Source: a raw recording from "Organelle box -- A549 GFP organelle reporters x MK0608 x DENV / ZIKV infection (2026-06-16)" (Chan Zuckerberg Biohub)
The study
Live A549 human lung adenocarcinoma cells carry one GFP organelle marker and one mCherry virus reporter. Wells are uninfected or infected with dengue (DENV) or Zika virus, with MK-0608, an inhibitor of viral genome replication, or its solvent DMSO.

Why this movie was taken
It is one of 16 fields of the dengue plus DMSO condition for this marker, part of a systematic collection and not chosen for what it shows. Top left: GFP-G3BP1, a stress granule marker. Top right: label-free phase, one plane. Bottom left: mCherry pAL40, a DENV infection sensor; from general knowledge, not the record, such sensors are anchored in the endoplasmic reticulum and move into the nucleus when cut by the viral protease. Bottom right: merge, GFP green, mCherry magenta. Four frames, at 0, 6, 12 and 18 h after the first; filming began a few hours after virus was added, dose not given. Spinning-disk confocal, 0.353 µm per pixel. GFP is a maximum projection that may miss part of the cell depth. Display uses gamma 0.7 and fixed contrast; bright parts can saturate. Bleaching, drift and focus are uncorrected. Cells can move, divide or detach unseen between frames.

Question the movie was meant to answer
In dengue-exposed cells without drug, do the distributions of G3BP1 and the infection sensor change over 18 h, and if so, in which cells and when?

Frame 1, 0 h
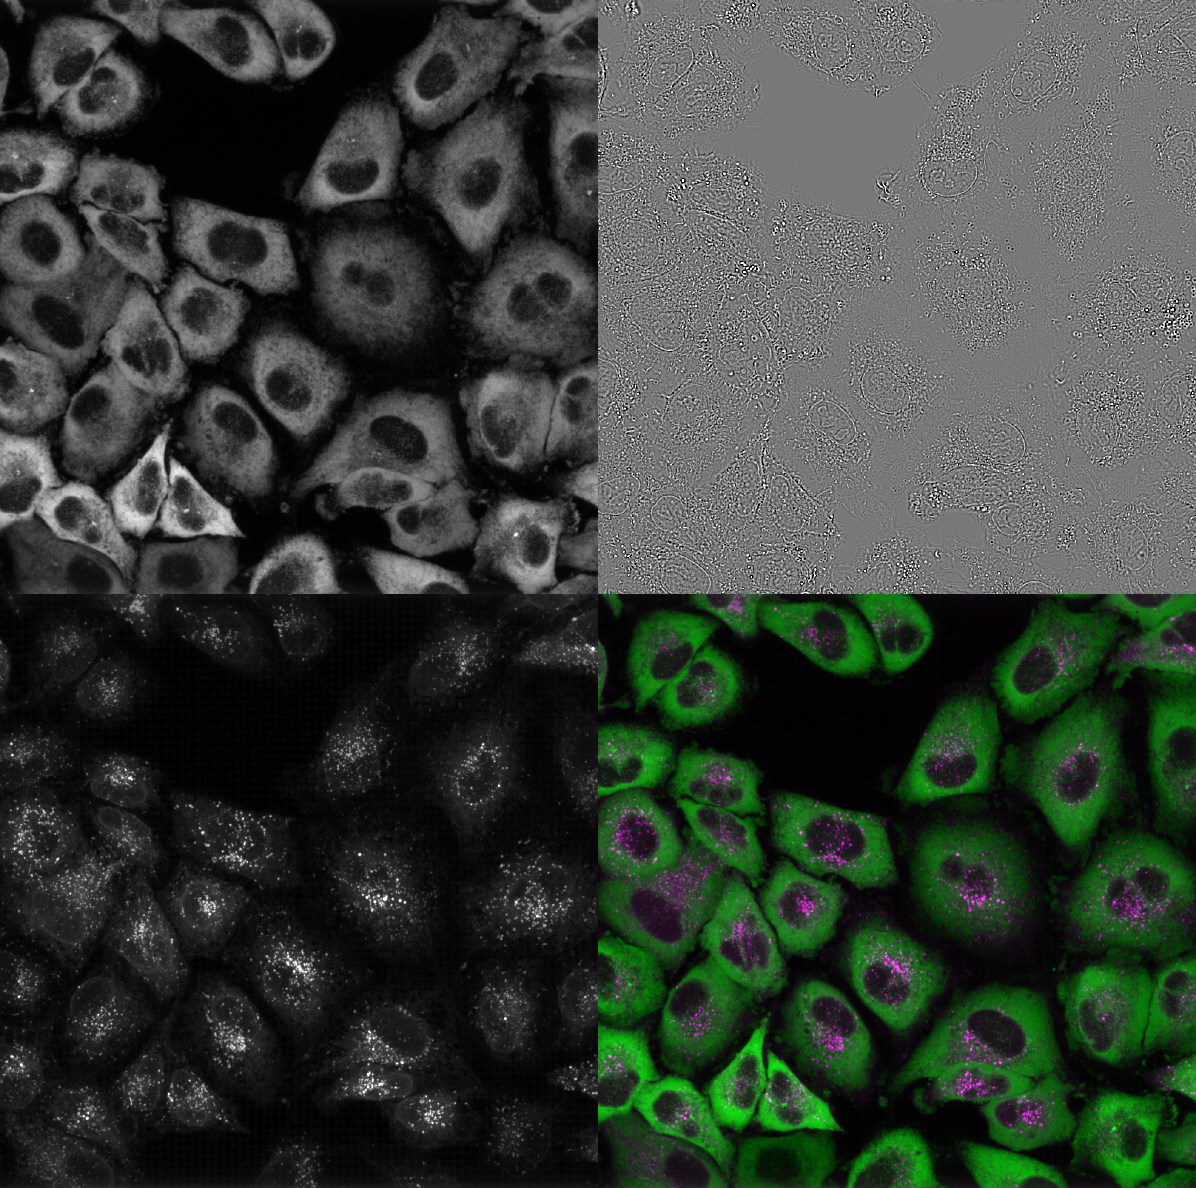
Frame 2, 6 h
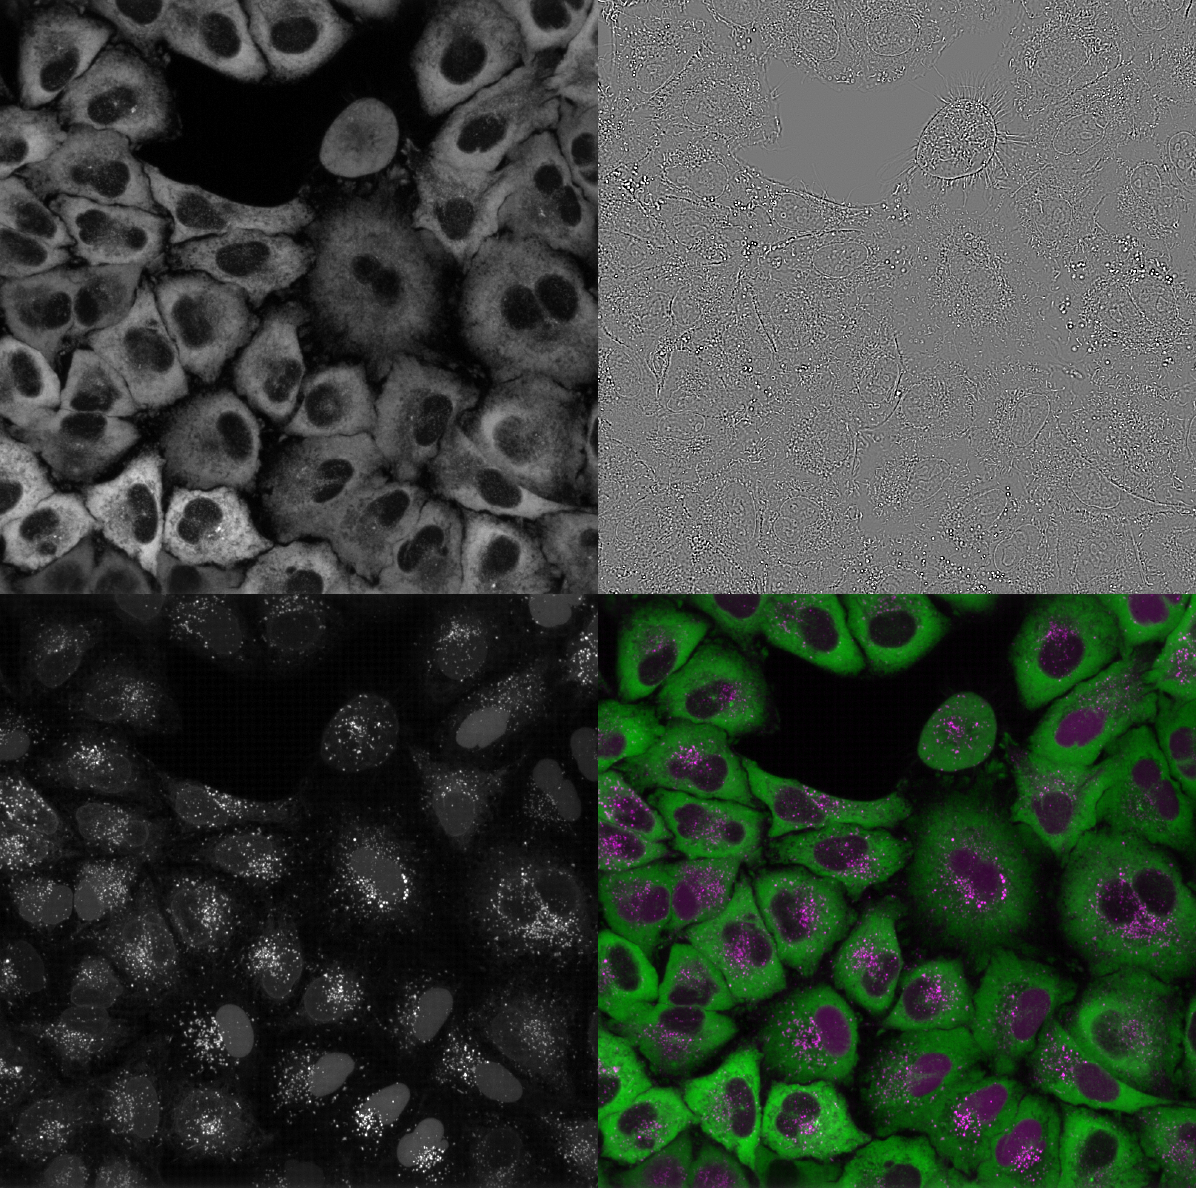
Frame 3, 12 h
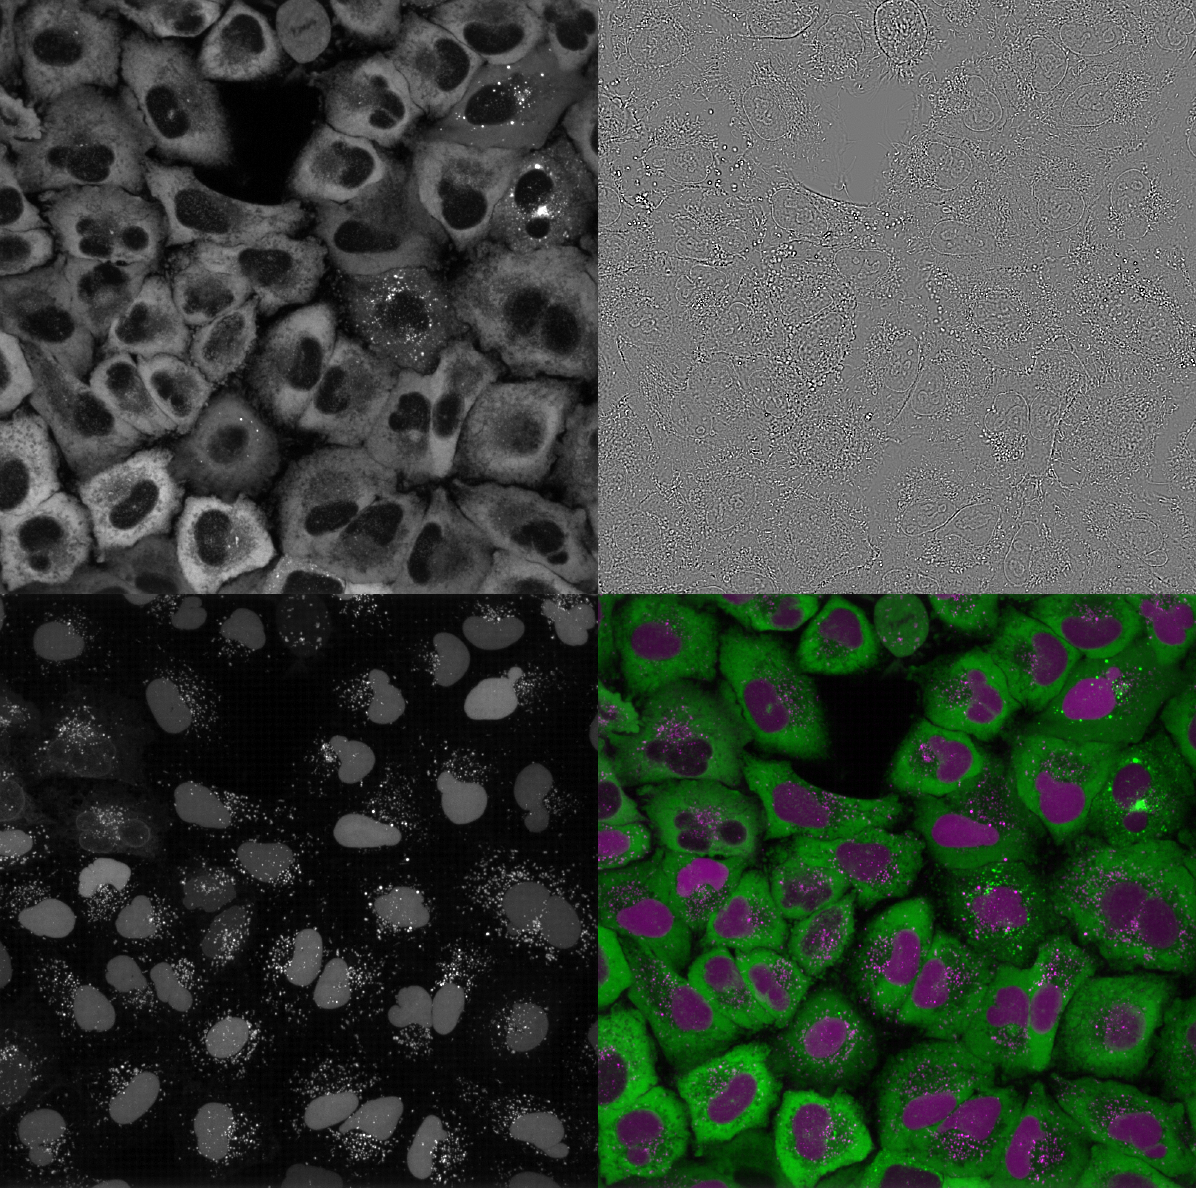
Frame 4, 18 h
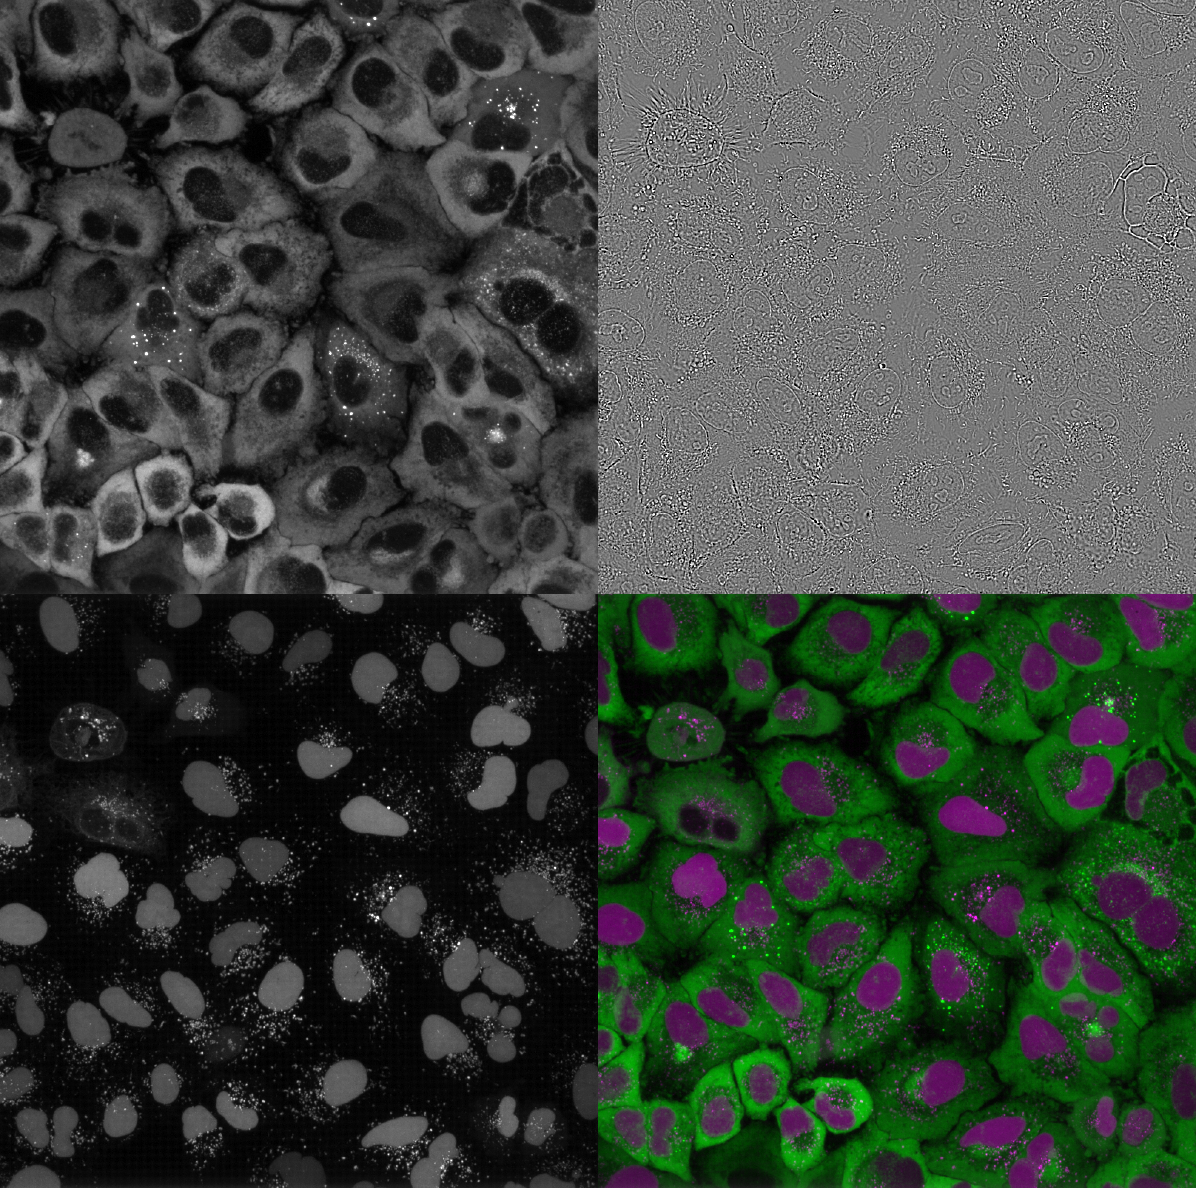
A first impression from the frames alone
G3BP1 condenses hours after sensor cleavage, and only in a minority of cleaved cells. Most nuclei are sensor-filled by 12 h and nearly all by 18 h, yet only about three to six cells hold many scattered G3BP1 foci. The right-edge binucleate cell shows the order: nuclei unfilled at 6 h, filled with dispersed G3BP1 at 12 h, foci at 18 h. Flaviviruses are known to suppress stress granules, so the foci could mark cells where double-stranded RNA sensing overcomes that block (inference). The cause of the split between cells is unknown. It could be dsRNA load, PKR or RNase L level, or brief granules missed by 6 h sampling.

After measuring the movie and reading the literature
G3BP1 granules come and go after dengue sensor
In one well of dengue-exposed lung cells the infection sensor fills most nuclei, and at any one time point only about one filled nucleus in fifteen to twenty belongs to a cell with many G3BP1 granules, which had gone six hours later in five of nine cells followed.

What cannot be tested comes first: four frames 6 h apart, no dsRNA, PKR, eIF2alpha or RNase L readout, one infected well. Cause, and how many cells ever form granules, stay open.

The observation holds. The right-edge binucleate cell has unfilled nuclei and smooth G3BP1 at 6 h, filled nuclei with 1 bright focus at 12 h, and 24 foci at 18 h. Foci-bearing cells occur in 4 of 4 dengue+DMSO fields and 0 of 1 uninfected field; one weak case was seen in 1 drug-treated dengue field. Clusters of ten or more foci number 7 per 143 filled nuclei at 12 h and about 12 per 170 at 18 h, a lower bound by a detector tuned on these movies. The foci are not mCherry bleed-through.

The order is supported but not universal. Of six cells with foci at 12 h, four had clearly advanced nuclear sensor at 6 h for their field; two were below the fill level then, and 6 h sampling cannot say which came first in them. For foci first seen at 18 h the test has little power, since most nuclei had filled by 12 h. A sensitive, accumulating sensor would be seen first in any case.

The first reader's split into two kinds of cell is where the reading must narrow. Of nine cells followed from 12 to 18 h, five lost all or nearly all foci (44 to 0, 16 to 0, 23 to 4, 7 to 1, 9 to 0), three kept them and one became vacuolated. So a snapshot minority is not the number that ever respond. It does not follow that most cells respond. Nuclear sensor brightness did not separate cells with and without foci, in a weak test (p=0.74). Projection or focus might hide some foci, though whole-cell loss beside sharp neighbours makes this unlikely.

Best explanation (inference): viral dsRNA sensing condenses G3BP1 into stress granules or RNase L-dependent bodies, for a limited time and out of step between cells. RNase L bodies form in dsRNA-treated A549 and dengue activates RNase L unevenly there, but in most infected cells, more than the 5-7% with foci here.

The record reports no result. The nearest opened paper, Roth et al. (PMC5225315), mentions few, sporadically oscillating granules in dengue-infected Huh7. What is left as new is the pairing with a protease sensor in live A549 cells: a new case of a known kind. Imaging every few minutes, counting cells that ever form foci, would decide between a responder minority and passing granules in many.

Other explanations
1. Stable responder minority (PKR, RNase L, dsRNA load): 5 of 9 cells losing foci shows the mark is not stable in time, but does not show that other cells ever form foci. Nuclear sensor level at 18 h did not separate nuclei with >=5 nearby foci from others (35 vs 135, medians 1.01 vs 1.00, p=0.74), a weak test because the window includes neighbours. About 40%.
2. Passing or oscillating granules in many infected cells, undersampled at 6 h: supported by 5 of 9 losses and by oscillating granules reported in dengue-infected Huh7; 3 of 9 that kept foci speak partly against brevity. About 45%. Rivals 1 and 2 can both contribute.
3. Dying cells: 1 of 9 vacuolated by 18 h; the rest did not. About 10% as main cause.
4. Order is only reporter sensitivity: the sensor accumulates and reports early; 2 of 6 were not clearly filled first. This cannot be excluded and says nothing against the foci themselves.
5. Overexpression, imaging stress or solvent: no >=10 cluster in the single uninfected+DMSO field; well-to-well difference not excluded. About 5%.
6. Bleed-through: not supported.

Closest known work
Nearest, opened in passages: PMC5225315 (Roth 2017). It says the group previously found that dengue in Huh7 'induced few sporadically oscillating SGs', while its own fixed-cell eIF3B staining found none and arsenite granules were suppressed. Same: few, time-varying granules in dengue infection. Left as new: A549, GFP-G3BP1, and order against a protease sensor in the same live cells. The earlier oscillation paper it cites was not opened.
PMC8177694 (opened in part): dengue in A549 at 48 h activates RNase L in most but not all infected cells, with little NS3 difference; no granule timing in passages read. Note that 'most' contrasts with the 5-7% with foci here.
PMC7008361 (passages): dsRNA induces RNase L-dependent G3BP1 bodies in wild-type A549 (87% of cells after poly(I:C)); no dengue passage seen.
PMC9640912 (passages): live ER-anchored dengue protease reporter, nuclear from about 8 h after infection; no stress-granule passage seen.
PMC6613768 and PMC8857493: openings only, not opened; flavivirus disruption or disassembly of granules.

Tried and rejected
Could the data processing produce it? Maximum projection can miss or superpose foci and can make foci seem lost if they leave the imaged depth; loss of tens of foci at once in a flat cell with neighbours in focus is hard to explain so, but it is not excluded. Gamma, fixed contrast and saturation affect brightness of spots, not their presence; few pixels saturate. 6 h sampling can hide earlier foci and any oscillation.
Against or unhelpful: 2 of 6 cells below fill level at 6 h; 3 of 9 kept foci; no sensor-level difference (p=0.74); the C3_1 foci cell at (166,231) has almost no mCherry, so foci were also seen where cleavage cannot be judged; looser spot counts did not separate conditions (uninfected 162 spots at 18 h, dengue 277 to 461) and a check flagged most nuclei and crashed. The strict detector with a >=10 cluster threshold was set after seeing these, on the same movies. MK-0608 field: 26 filled nuclei and 0 clusters at 18 h against 7 of 143 at 12 h in DMSO predicts only about 1, so it is not evidence that replication is separately needed. The a check segmentation includes some non-nuclei and gave lower filled fractions (0.62 and 0.64 in main at 12 and 18 h) than the eye.

